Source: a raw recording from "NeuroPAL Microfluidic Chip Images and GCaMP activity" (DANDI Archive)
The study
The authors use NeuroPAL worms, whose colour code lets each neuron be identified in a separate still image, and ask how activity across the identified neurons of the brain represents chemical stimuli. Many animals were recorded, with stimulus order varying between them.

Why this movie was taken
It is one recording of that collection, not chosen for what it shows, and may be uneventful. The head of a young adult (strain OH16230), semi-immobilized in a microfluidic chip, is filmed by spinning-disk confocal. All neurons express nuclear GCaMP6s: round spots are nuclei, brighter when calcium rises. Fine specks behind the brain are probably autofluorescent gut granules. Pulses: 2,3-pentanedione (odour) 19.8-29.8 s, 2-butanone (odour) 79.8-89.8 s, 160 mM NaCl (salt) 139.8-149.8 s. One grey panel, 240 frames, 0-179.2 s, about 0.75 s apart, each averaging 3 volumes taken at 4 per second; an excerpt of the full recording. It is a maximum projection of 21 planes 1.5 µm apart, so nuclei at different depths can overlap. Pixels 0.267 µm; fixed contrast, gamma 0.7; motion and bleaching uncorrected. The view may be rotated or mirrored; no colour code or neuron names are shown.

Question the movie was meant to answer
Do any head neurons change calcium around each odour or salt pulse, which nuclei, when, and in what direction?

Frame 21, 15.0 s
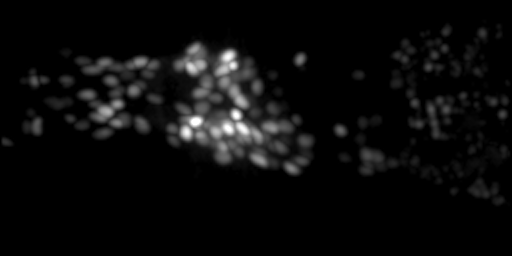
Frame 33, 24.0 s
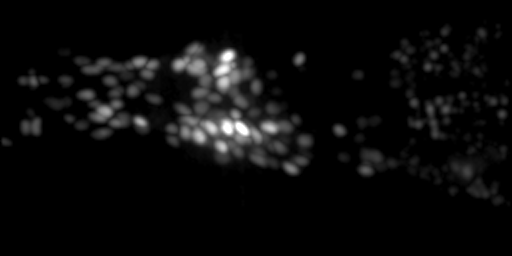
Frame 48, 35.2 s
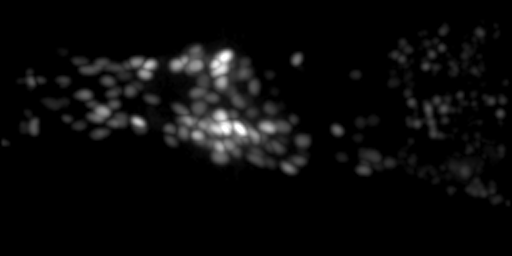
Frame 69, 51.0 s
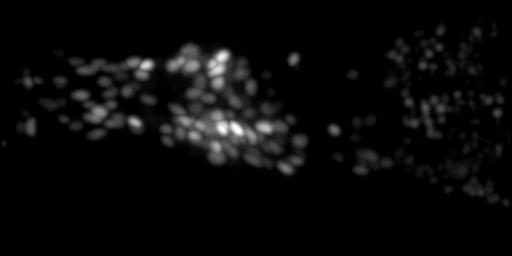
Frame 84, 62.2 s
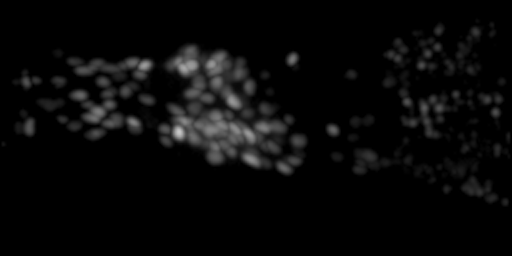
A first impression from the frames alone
Two small neurons mark only the early part of the opposing state and come apart from the sustained members near the first odour. Frames show both small nuclei bright at 15.0 and 20.2 s and dim by 24.0 s, while the large band and lateral-edge neurons stay high to about 55 s. Near 112.5-117.7 s both are bright again, and there the whole state ends within about 10 s. They lie on opposite sides at the same level, so they may be a left-right pair. The first long state could therefore be two phases: a roughly 10 s command, then a persistent state without it. The uncoupling begins within seconds of 2,3-pentanedione, so odour may have shut off the transient cells; this is inference from one trial. The notes describe only the central neuron as transient.

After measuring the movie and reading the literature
Two small neurons fade early in one long brain state
In one of three episodes of a shared brain state, two small worm-head neurons dimmed after about 10 seconds while a neighbour stayed bright, but an odour began during that same episode, which was also the only long one, so what dimmed them cannot be told from this animal.

The cells could not be named, no long state without odour exists in this excerpt, and the pair could not be matched in other animals. So the cause of the fade is untested.

What is seen: the head neurons alternate between two opposed activity patterns, in this worm and in 5 of 5 others. By analogy with immobilised recordings these are probably forward and reversal commands (inference). In the long state that starts at about 13.5 s, six seconds before the odour, two small nuclei rise with the ensemble and fall to half by 22.5-23.3 s, while a sustained neighbour stays above half until 57 s. The transient survives unmixing and local contrast.

The finding is narrower than first written. It holds in 1 of 3 states. In the second and third, both cells outlast the same neighbour, and their spans vary from 6 to 12 s. The fade is partial in the central cell. It is graded: other nuclei also decline from about 22 s, and three bright sustained nuclei touch the display ceiling, hiding any early decline.

Odour as the cause is not supported, nor excluded. Against it, decline reaches 90% at 19.0 and 19.7 s, at or before the 19.8 s valve, and in other animals some member fell early without a preceding pulse inside the state in 4 of 7 scorable states. Only one such case is clear: a nucleus in rec_16006534 that quits at 109.5 s in a state lasting to 127.5 s, and it was almost silent in that animal's first state. For odour, the steepest fall comes 1.6 s after the valve, and the only state that met odour is the one that shows the fade. That state is also the only long one, so the two cannot be separated. I put any odour effect at about 20%, a selective one at 12%.

Could the processing have made it? Maximum projection can merge C with a saturated neighbour about 4 µm away and may inflate its plateau; a bystander nucleus also slips slightly at 20-27 s. Averaging three volumes limits timing to about 0.75 s, too coarse to order decline and valve confidently. The excerpt drops raw frames before 163 and after 882, which may hold further states. None of these readily makes a fall of about 70 units in two separated nuclei.

The nearest paper opened separates reversal from sustained reversal in immobilised worms; others report members with distinct time courses. What is left is two unnamed cells in one state: an ordinary case of a known kind, most likely. Names from the NeuroPAL still and long states with and without odour would settle it.

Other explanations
1. 2,3-pentanedione, selectively or broadly, cut the cells' activity: about 20%. For: 1 of 1 odour-meeting state shows the fade, 0 of 2 others; steepest fall 1.6 s after the valve; three further nuclei turn down from about 21.8 s. Against: decline starts no later than the valve; early-falling members occur without odour in other animals. Fluid delay unknown, one trial.
2. Head-bend or turn neurons whose bouts merely coincide with state onset: about 10%. For: (189,124) behaves like this. Against: C and L fire mainly within the three states.
3. Projection, focus or bleed-through: about 5%. For: C lies about 4 µm from a saturated nucleus; bystander (250,87) slips at the same time. Against: unmixing and local contrast keep the transient; bystander (291,59) has no step near 20 s, though it steps at about 79 s.
Left-right pair (a separate question): same head level, about 15 µm apart, correlation 0.87; but C correlates equally (0.87) with (216,68), so correlation does not single out L. Untested.

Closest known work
Nearest: PMC12350842 (opened), which uses Kato et al. labels for immobilised worms separating reversal (REV, REV1, REV2) from sustained reversal (REVSUS). Same: an initial and a sustained phase. Differs: state labels and models; the passages read do not describe cells active only early. Left as new: at most these two unnamed cells in one state.
PMC6624016 (opened): uses the Kato et al. states; reversal (RISE) precedes backward locomotion, and RIML activity differs between animals there. No odour question in the passages read.
PMC13246447 (opened): moving worms; SAA oscillations grow during reversals and fall at the turn. Same: reversal members differ in time course. Differs: named cells, real behaviour.
PMC7014571 (opened): forward and reverse command states persist in immobilised worms with faster SMD and DB activity.
PMC13661047 (opened): AVA, RME, SMDD and SMDV clusters in restrained worms; bacterial stimuli.

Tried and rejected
Early-only activity as a rule of the state: rejected, 1 of 3 states. A fixed 10 s duration: rejected, spans run 6.0-12.0 s. Bleed-through as the whole cause: rejected by unmixing and local contrast, though it may inflate C's plateau. Saturation as the whole cause: rejected, because band is below the ceiling for most of the state and still differs; it does hide decline in three others. Repeated frames: none. Automatic search for early-falling members: 5 of 7 states, but rec_16006544 is general decay, (182,116) in rec_16006534 re-fires at about 115-125 s, and (218,81) in rec_16006539 fires repeatedly, so only (209,115) is counted as clear. Identities such as AVE, RIM or SAA: not assigned.

